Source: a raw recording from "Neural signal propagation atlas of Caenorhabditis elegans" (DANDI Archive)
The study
The authors stimulate single head neurons of immobilized, awake C. elegans one at a time while imaging calcium across the head, to measure how activity passes between neurons and compare this with the anatomical wiring.

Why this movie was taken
It is a short excerpt of one recording among many (113 wild-type-background animals), not chosen for what it shows. Worm 99 is a young adult, strain AML462, with nuclear GCaMP6s (brighter = more calcium) and the light-activated actuator GUR-3/PRDX-2 throughout its neurons. Left: fluorescence; small spots are neuronal nuclei, much larger blobs probably not neurons. Right: change relative to the first 7 s, orange up, blue down, saturating at ±88%, each frame averaged with the one before. A ring marks the laser's aim from 3 s before a pulse, red during it. Two-photon pulses: IL1VL at 7.3 to 7.8 s, CEPVR at 38.1 to 38.6 s. 119 frames, 2 per second, 0 to 58.99 s; scale not recorded. Each frame is a maximum projection of about 25 planes, so depth is lost. Motion and bleaching are uncorrected: movement gives paired orange and blue edges, and a flash only during a pulse can be laser artefact.

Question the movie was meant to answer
Does calcium change in the targeted neuron or in other neurons after each pulse, and if so where, when and in which direction?

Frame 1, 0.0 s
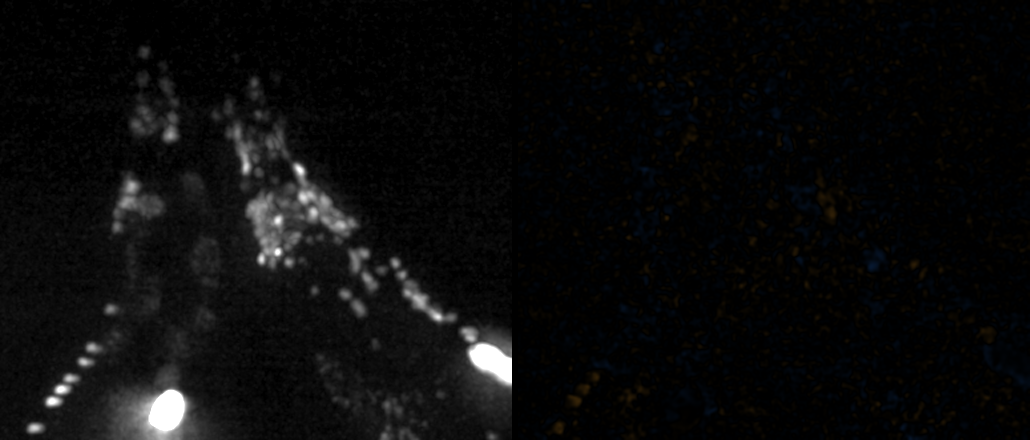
The worm's head neurons are at their pre-stimulus baseline, awake but not yet driven. Their somata sit in ganglia around the nerve ring, where they signal through chemical synapses, gap junctions and neuropeptides, mostly with graded potentials. Nuclear GCaMP6s reports calcium reaching each nucleus, so it trails membrane voltage and cannot show which connection carried a signal. The dense central group of nuclei is the head ganglia, continuing backward into a chain that is probably the retrovesicular ganglion and start of the ventral cord. A second piece of body lies alongside, unconnected to that chain, with its own small cluster, large pale bodies and an evenly spaced row. It is perhaps the same animal's folded-back tail or a neighbouring worm, and the row is probably ventral cord motor neurons. The two very bright, large bodies are probably not neurons.

The experiment will drive IL1VL, an inner labial mechanosensory neuron that also contacts head muscle, and later CEPVR, a dopaminergic mechanosensory cephalic neuron. Light is thought to generate peroxide, which PRDX-2 relays to GUR-3, producing a depolarizing calcium entry; in the native I2 neurons the peroxide response needs both proteins [PMC9521893]. Two-photon aiming should confine this to the target, so later changes elsewhere could reflect transmission, though spontaneous activity must be excluded.

Brightness differs between nuclei, but this may reflect expression and depth as much as calcium. The change map is nearly flat: a weak rise and a weak dip among the central nuclei, and slight rises along the row. These are probably spontaneous fluctuation or small movements, and no ring is present.

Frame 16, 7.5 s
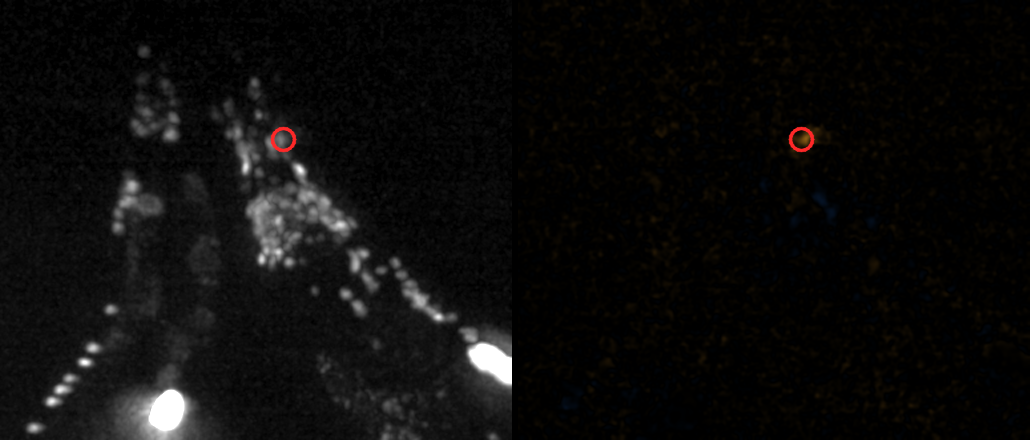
IL1VL is now being driven, about 0.2 s into its pulse, and fluorescence at the aimed spot has doubled after staying flat while the laser was only aimed. Nearly empty tissue just beside the nucleus brightens far more in proportion, and a faint rise is scattered across the field, so most of this is probably laser light. If GUR-3/PRDX-2 has opened a depolarizing conductance, calcium may be starting to reach the nucleus, but nuclear entry and GCaMP6s binding are slow on this timescale. Only a rise outlasting the pulse would establish activation.

No other neuron shows a convincing response yet. A few central ganglion nuclei are slightly below baseline, and some of these were already sinking by 6 s, so they cannot be credited to IL1VL. One bright nucleus inside the ganglion is about a fifth lower in this frame than at 7.0 s, but it flickered by as much near 4 s, so one frame proves nothing. Earlier, several central nuclei rose briefly at 1 s and faded by 2.5 s, which is probably ongoing spontaneous activity and sets the background for judging any transmission.

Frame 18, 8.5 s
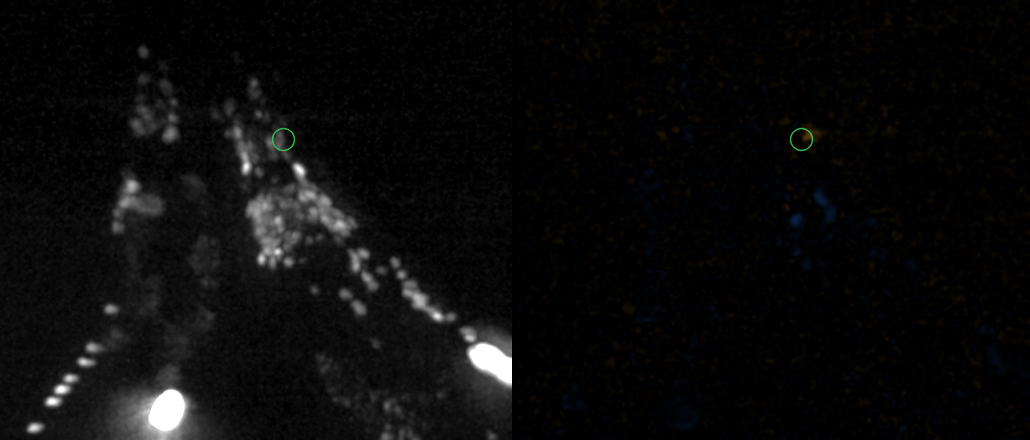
IL1VL has not yet shown a sustained calcium response. Its fluorescence doubled at 7.5 s, was about a quarter up at 8.0 s and is back at baseline by 8.5 s; the faint patch left at the nucleus's edge is carry-over from averaging each frame with the one before. GCaMP6s usually decays over a second or more, so so brief a signal, strongest in the nearly empty tissue beside the nucleus, fits laser light better than calcium entry. A weak, short GUR-3/PRDX-2 response remains possible. The faint rise in a separate cluster and across the background vanishes with it, so it is probably stray light rather than transmission.

One central ganglion neuron changes at the right moment to matter. Its nucleus flickered around baseline until 7.0 s, then fell by about a quarter at 7.5 to 8.0 s and has not recovered, while bright nuclei nearby keep their signal. Its calcium may be falling through inhibition or lost excitatory drive, which makes it the best candidate for an effect of IL1VL. However, IL1VL itself shows no calcium rise, a single coincidence can be spontaneous, and a focal shift is not excluded. A few other ganglion nuclei were already sinking before the pulse and continue to do so.

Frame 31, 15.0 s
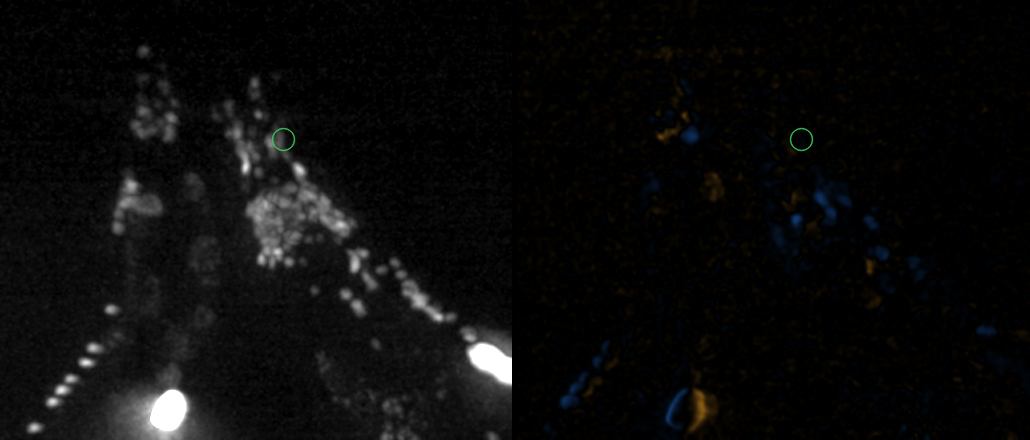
IL1VL shows no lasting calcium response: its signal is at baseline from 8.5 s and stays so through 15 s. GCaMP6s should have shown a slow rise by now, so this supports reading the earlier flash as mostly laser light, with any activation too weak to see here.

A growing set of neurons instead loses signal. The central ganglion nucleus that dropped at the pulse stays down and sinks further, to about 40% below baseline. One nucleus in the separate cluster, steady until 7.5 s, slides from about 8 s and is roughly a third down by 15 s. A few ganglion and posterior-chain nuclei also sink gradually, some since before the pulse. Most nuclei keep their brightness, so uniform bleaching is excluded, and tonic calcium is probably falling in a subset. The staggered starts look more like a slow spontaneous change in network state than one shared inhibitory input, although two of the falls begin at or just after the pulse, so some effect of IL1VL cannot be ruled out.

A large, faint body in the adjacent body piece brightens briefly around 13 to 15 s, but its size makes a neuron doubtful. Paired edges on that piece's row and bright body, strongest at 15 s, show it shifting. The head ganglia stay in place, so this movement does not explain their dimming.

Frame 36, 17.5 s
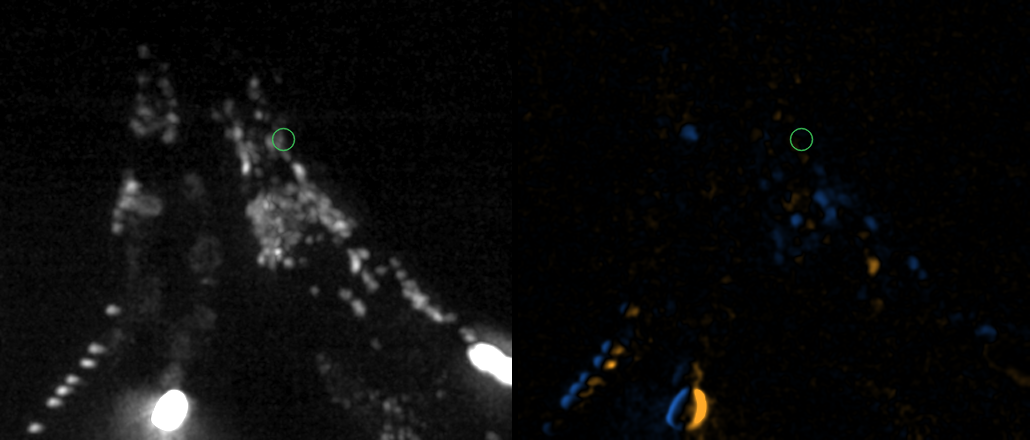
The body piece beside the head is shifting slightly in its mount. From 15.5 s, paired edges spread along its row of nuclei and strengthen on the bright body, all displaced toward the head. These pairs mark displacement, so they give no evidence of motor neuron calcium. Body-wall muscle tension is probably moving this piece, though passive drift would look the same. The head ganglia do not move with it, so their changes need another cause.

IL1VL stays flat ten seconds after its pulse, so a delayed response looks unlikely. The dimmed central ganglion nuclei and the one in the separate cluster hold their low signal, which favours a sustained calcium decrease over movement.

One nucleus in the posterior chain brightens from about 15 s and is roughly a third or more above baseline by 17.5 s, while the separate nucleus touching it keeps sinking. The chain is stationary, so these are probably two neighbouring neurons whose calcium is changing in opposite directions. The rise starts some seven seconds after IL1VL's pulse, from a target that showed no response, so spontaneous activity is likelier than transmission. The large faint body's brightening largely subsided by 16.5 s.

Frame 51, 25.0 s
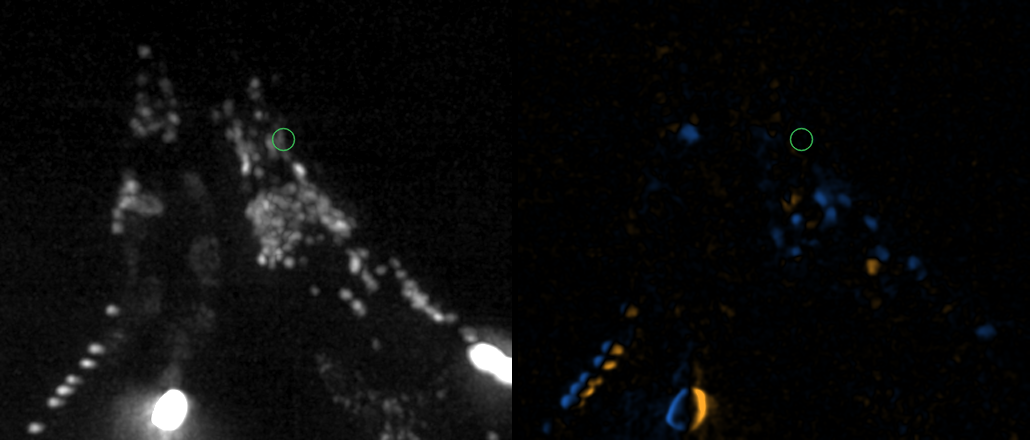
The network continues to drift into its altered state, with no response in IL1VL, whose nucleus remains flat almost 18 s after its pulse. The ganglion nucleus that fell first has levelled off near half its starting signal, and the nucleus in the separate cluster is also about half down. At the ganglion's posterior edge another bright nucleus, nearly steady until about 17 s, is now clearly falling. The neurons therefore lose tonic calcium one after another rather than together. The typical nucleus has lost only 2 to 3%, so bleaching cannot explain this, although a local focal shift could add to it. The sequence is probably spontaneous.

The posterior-chain nucleus stays 30 to 45% above baseline, with only frame-to-frame flicker, while its neighbour remains dim. Both nuclei keep their positions, which supports calcium changing in opposite directions in two neighbouring neurons.

The row and bright body in the adjacent body piece keep nearly constant paired edges, so that piece has settled into its shifted position for now.

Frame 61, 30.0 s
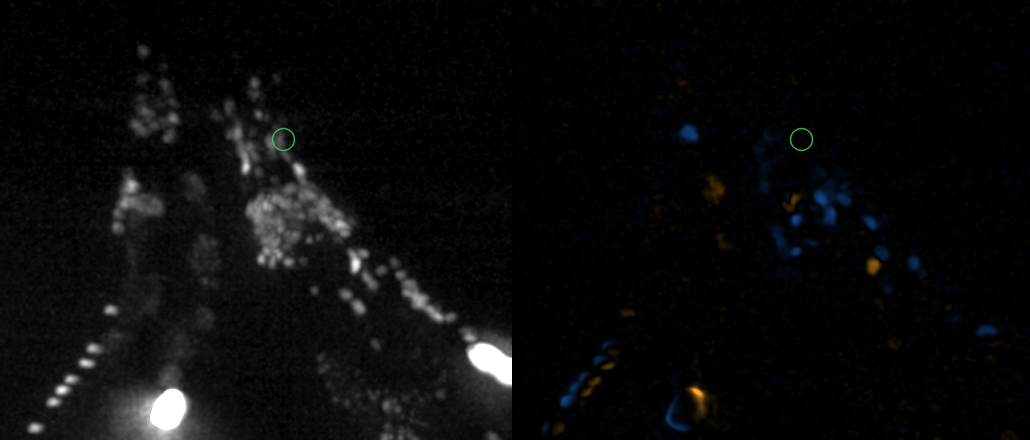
The body piece beside the head is slowly relaxing back toward its starting position. Paired edges on its row and bright body weaken from about 27.5 s, most clearly by 30 s. Partial release of muscle tension or passive recoil would fit; neither requires a calcium change in motor neurons.

The dimmed nuclei of the central ganglion and separate cluster stay low, and the nucleus at the ganglion's posterior edge has now lost almost half its signal. Because the head has stayed in place while the adjacent piece moved and returned, displacement does not explain these losses; they favour a sustained fall in tonic calcium, although a local focal shift remains possible. IL1VL is still flat more than 22 s after its pulse.

Two nuclei go the other way. The posterior-chain nucleus stays raised despite flicker, with its neighbour still dim. A small isolated nucleus behind the ganglion, flat until about 20 s, has been creeping up since about 25 s and is roughly 20% above baseline. Neither shows a paired edge of displacement, so both are probably spontaneous calcium increases. The large faint bodies in the adjacent piece also brighten around 30 s; these are probably non-neuronal tissue moving or changing focus.

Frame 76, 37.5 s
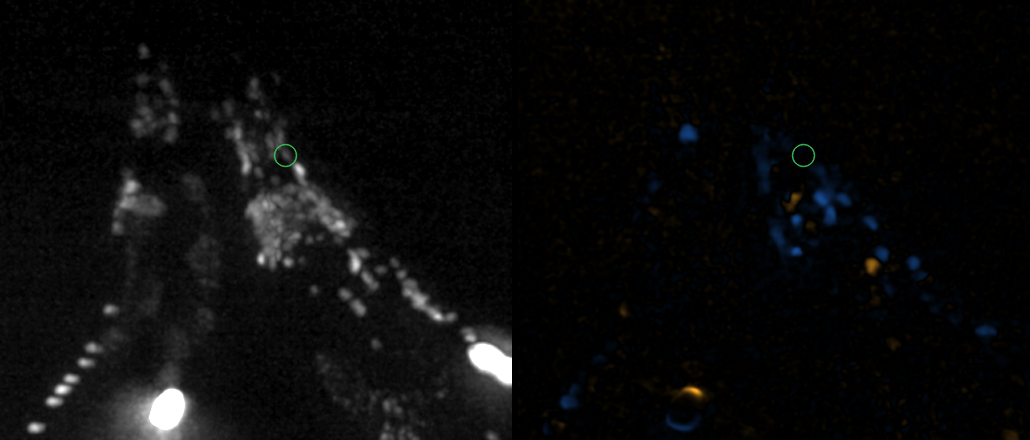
CEPVR is about to be driven against a brain that is already in a changed, uneven activity state. The laser is aimed at CEPVR by 36.0 s, and its nucleus has stayed flat from the start through 37.5 s, giving a long, clean baseline. IL1VL has ended its observation window without a visible lasting response, although one ganglion neuron dropped at the moment of its pulse.

The nuclei that dimmed first in the central ganglion and separate cluster have levelled off at roughly half their starting signal. The strip of nuclei just anterior to the ganglion has been sinking since about 27 s, its brightest nucleus now by about 30%, and the bright nucleus just behind CEPVR is down about 15%. The spread continues while the adjacent body piece returns most of the way and the head stays still, so a fall in tonic calcium in some neurons remains the best explanation, with a local focal shift not excluded.

The bright body in the adjacent piece keeps a pair of edges, now aligned lengthwise, so its sideways shift relaxed while some axial displacement remains. The large faint bodies' brightening has faded by 34 s, fitting transient movement or focus. The posterior-chain nucleus is about 50% above baseline and the isolated nucleus behind the ganglion about 30%. Both rises precede the pulse and cannot be credited to CEPVR.

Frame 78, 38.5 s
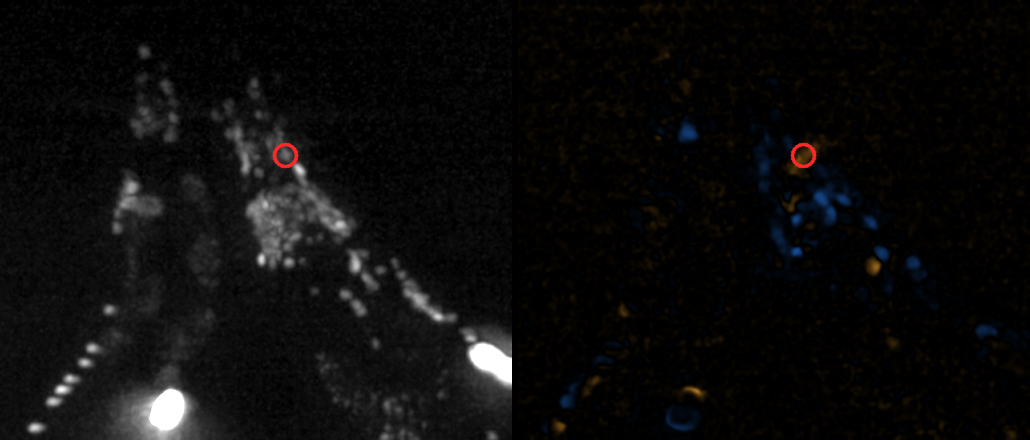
CEPVR is now being driven, about 0.4 s into its pulse, and fluorescence at its nucleus has doubled after staying flat through 38.0 s; averaging with the preceding frame makes this look smaller in the change map. If GUR-3/PRDX-2 is depolarizing the cell, calcium may be starting to reach the nucleus. However, the signal spills beyond the aimed nucleus on both sides, and a faint rise appears across the background, much as during the IL1VL pulse, so laser light is the likelier source. Persistence after the light ends will be the test.

No other neuron shows a convincing response. The dimmed nuclei of the central ganglion and separate cluster stay low, and the posterior-chain and isolated posterior nuclei were already bright before the pulse. Paired edges return on the outermost nuclei of the adjacent body piece by 38.0 s, before the pulse, so that piece is shifting again independently of CEPVR, and those edges do not indicate motor neuron activation.

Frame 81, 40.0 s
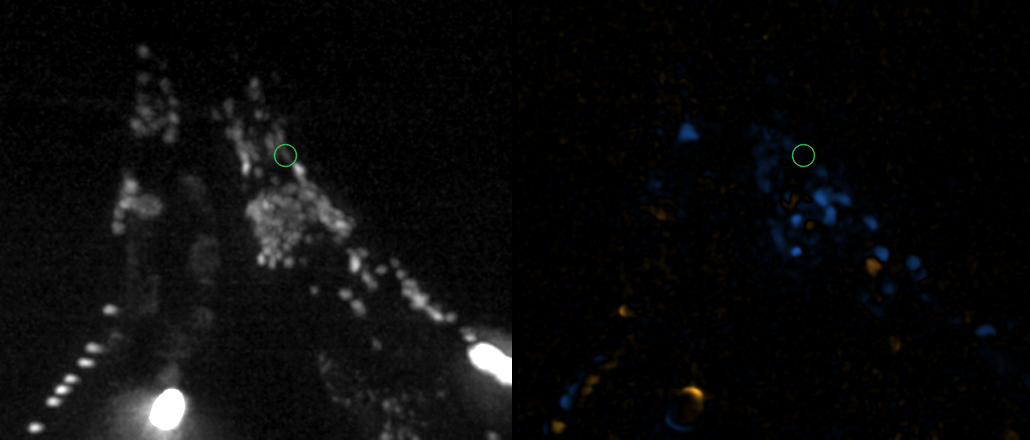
CEPVR has not yet shown a sustained calcium response. Its fluorescence returned to baseline in the first frame after the pulse, at 39.0 s; the faint glow still drawn then is averaging with the flash frame. So abrupt a loss fits laser light better than GCaMP6s decay, though a weak or slow GUR-3/PRDX-2 response cannot be excluded this early.

Two small rises elsewhere coincide loosely with the pulse. A nucleus at the tip of the separate cluster is brightest at 39.0 s and gone by 40.0 s, which is within its usual flicker. One inside the central ganglion stays up through 39.5 s and is fading at 40.0 s. That ganglion nucleus outlasts the flash, so a brief calcium transient is possible, but it rose by at least as much around 20 s with no pulse, so spontaneous activity is likelier. Neither is good evidence of transmission.

The dimmed neurons stay low, so the pulse has not shifted the lowered tonic state. The bright body's leading edge strengthens by 40.0 s, indicating continued slight movement of the adjacent body piece.

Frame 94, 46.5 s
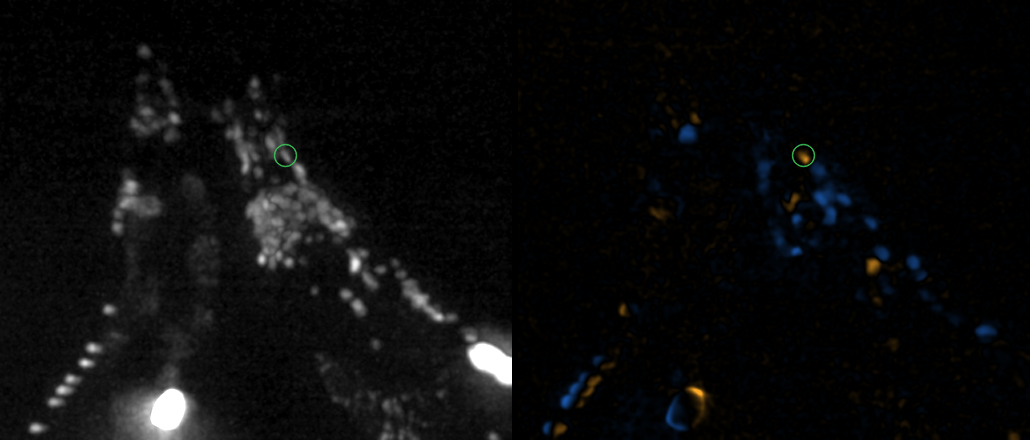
CEPVR's calcium is now climbing. Its nucleus stays at baseline through 42.0 s, lifts from about 42.5 s, some four seconds after the pulse, and is roughly 75% above baseline by 46.5 s. The laser is long off, so this is not a light flash, and the head has shifted by less than a twentieth of a nuclear width, so displacement is a poor explanation. CEPVR was flat for the preceding 38 s, so a rise this large so soon after its own stimulation is probably a slow GUR-3/PRDX-2 response, with spontaneous activation still possible. In companion recordings from this dataset, other targets such as AIYR also lost the laser flash first and then climbed for about ten seconds, so a slow build-up is not unusual for this actuator.

The bright nucleus just behind CEPVR has sunk to about a third below baseline. It is a separate neuron that began dimming well before the pulse, not the trailing edge of CEPVR.

The adjacent body piece is shifting again: from 42.0 s paired edges spread along its row, displaced as in the earlier shift, and strengthen on the bright body. The curved patch inside the central ganglion remains raised, as it has since before the pulse. The dimmed neurons stay low, and none shows a clear, timed response to CEPVR's rise.

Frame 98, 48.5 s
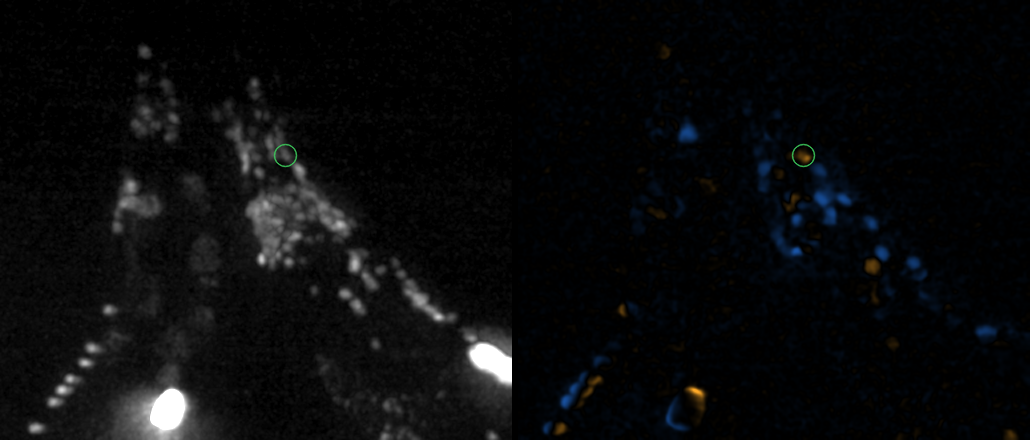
CEPVR's calcium holds a plateau for another two seconds, about ten seconds after its pulse. Its signal stays roughly 75% above baseline, and the dips and peaks between frames are flicker. A plateau this long fits sustained calcium better than a brief transient. It began about four seconds after the light, which is slow for direct drive but within the range that GUR-3/PRDX-2 targets show in companion recordings, so a slow direct response remains the likelier reading, with spontaneous activity not excluded.

No other neuron clearly follows CEPVR. The lowered nuclei in the central ganglion and separate cluster stay low. The bright neuron just behind CEPVR continues to lose signal, but its decline began long before the pulse and shows no sharp change of pace, so inhibition by CEPVR is only a guess. The bright patches beside the dim nucleus in the separate cluster fade by 48.0 s while that nucleus stays low, again favouring a calcium decrease over movement there. The row and bright body of the adjacent piece keep their paired edges, so it remains shifted.

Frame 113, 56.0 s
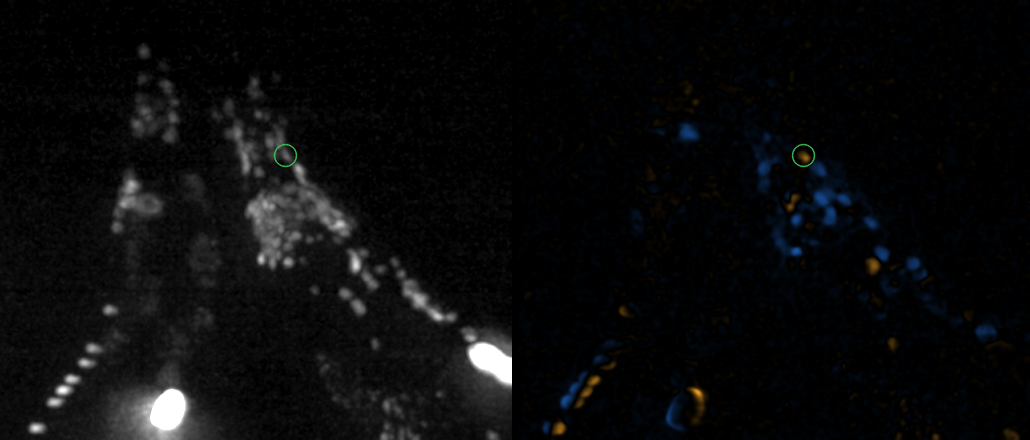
CEPVR's calcium signal stays above baseline through 56.0 s, more than 17 s after its pulse. It holds at about 75 to 80% from 46 s to 54 s and is slightly lower by 55.5 s. Such a sustained elevation fits tonic activity, and CEP neurons can hold raised calcium for minutes after a worm enters food [PMC4872038]. A slow GUR-3/PRDX-2 response is probable, but one pulse cannot prove it.

A small isolated nucleus posterior to the central ganglion has strengthened again, from about 30% above baseline to 50 or 60% around 54 to 55 s. It has been rising since about 25 s, well before CEPVR was stimulated, so its rise is probably spontaneous; only this late extra step could follow CEPVR, and there is no evidence that it does. No dark edge accompanies it, which favours calcium over sideways movement.

Extra spots in the ganglion and posterior chain at 55.0 s vanish by 56.0 s, so they are flicker. The lowered neurons remain low, now about ten nuclei, and the posterior-chain nucleus stays about 50% above baseline.

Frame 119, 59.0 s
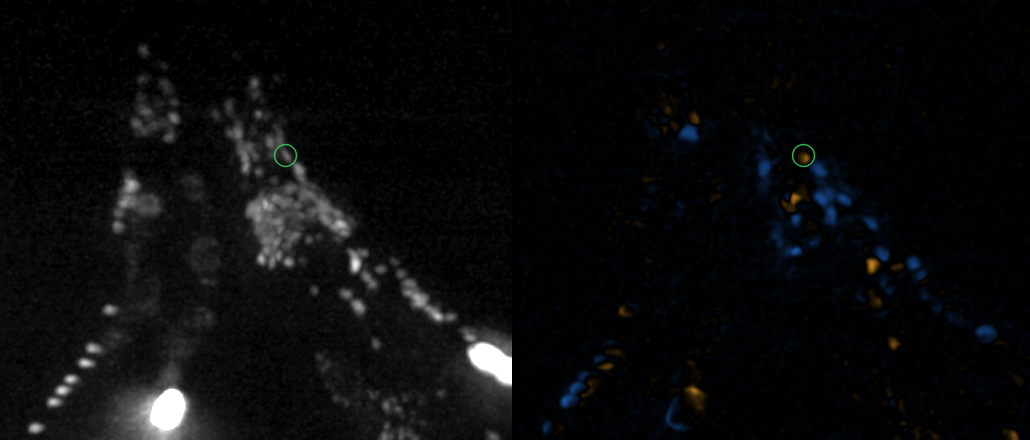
The recording ends with CEPVR's calcium still raised, about 60% above baseline over the last few seconds against 75 to 80% on its plateau. It may be starting to subside, but the drop is close to its flicker, so the response outlasts the recording, some 20 s after the pulse. The isolated posterior nucleus also remains elevated through 59.0 s, still without evidence that CEPVR caused it.

The adjacent body piece relaxes only slightly, and new small patches appear around the dim nucleus in the separate cluster at 59.0 s, probably from movement there. The patch inside the central ganglion also looks larger in this frame, but one frame cannot show a lasting change. The lowered neurons stay low.

Overall, IL1VL gave no detectable calcium response, while CEPVR gave no immediate one but a large, sustained rise from about four seconds after its pulse, probably a slow response to the light. No later change elsewhere can be confidently called transmission. The closest candidate is the central ganglion neuron that fell by about a quarter just as IL1VL was pulsed. The most consistent change is the sustained dimming that spread neuron by neuron, probably a fall in tonic calcium in roughly a tenth of the nuclei. Uniform bleaching and sideways movement are too small to explain it; a focal shift is not excluded.

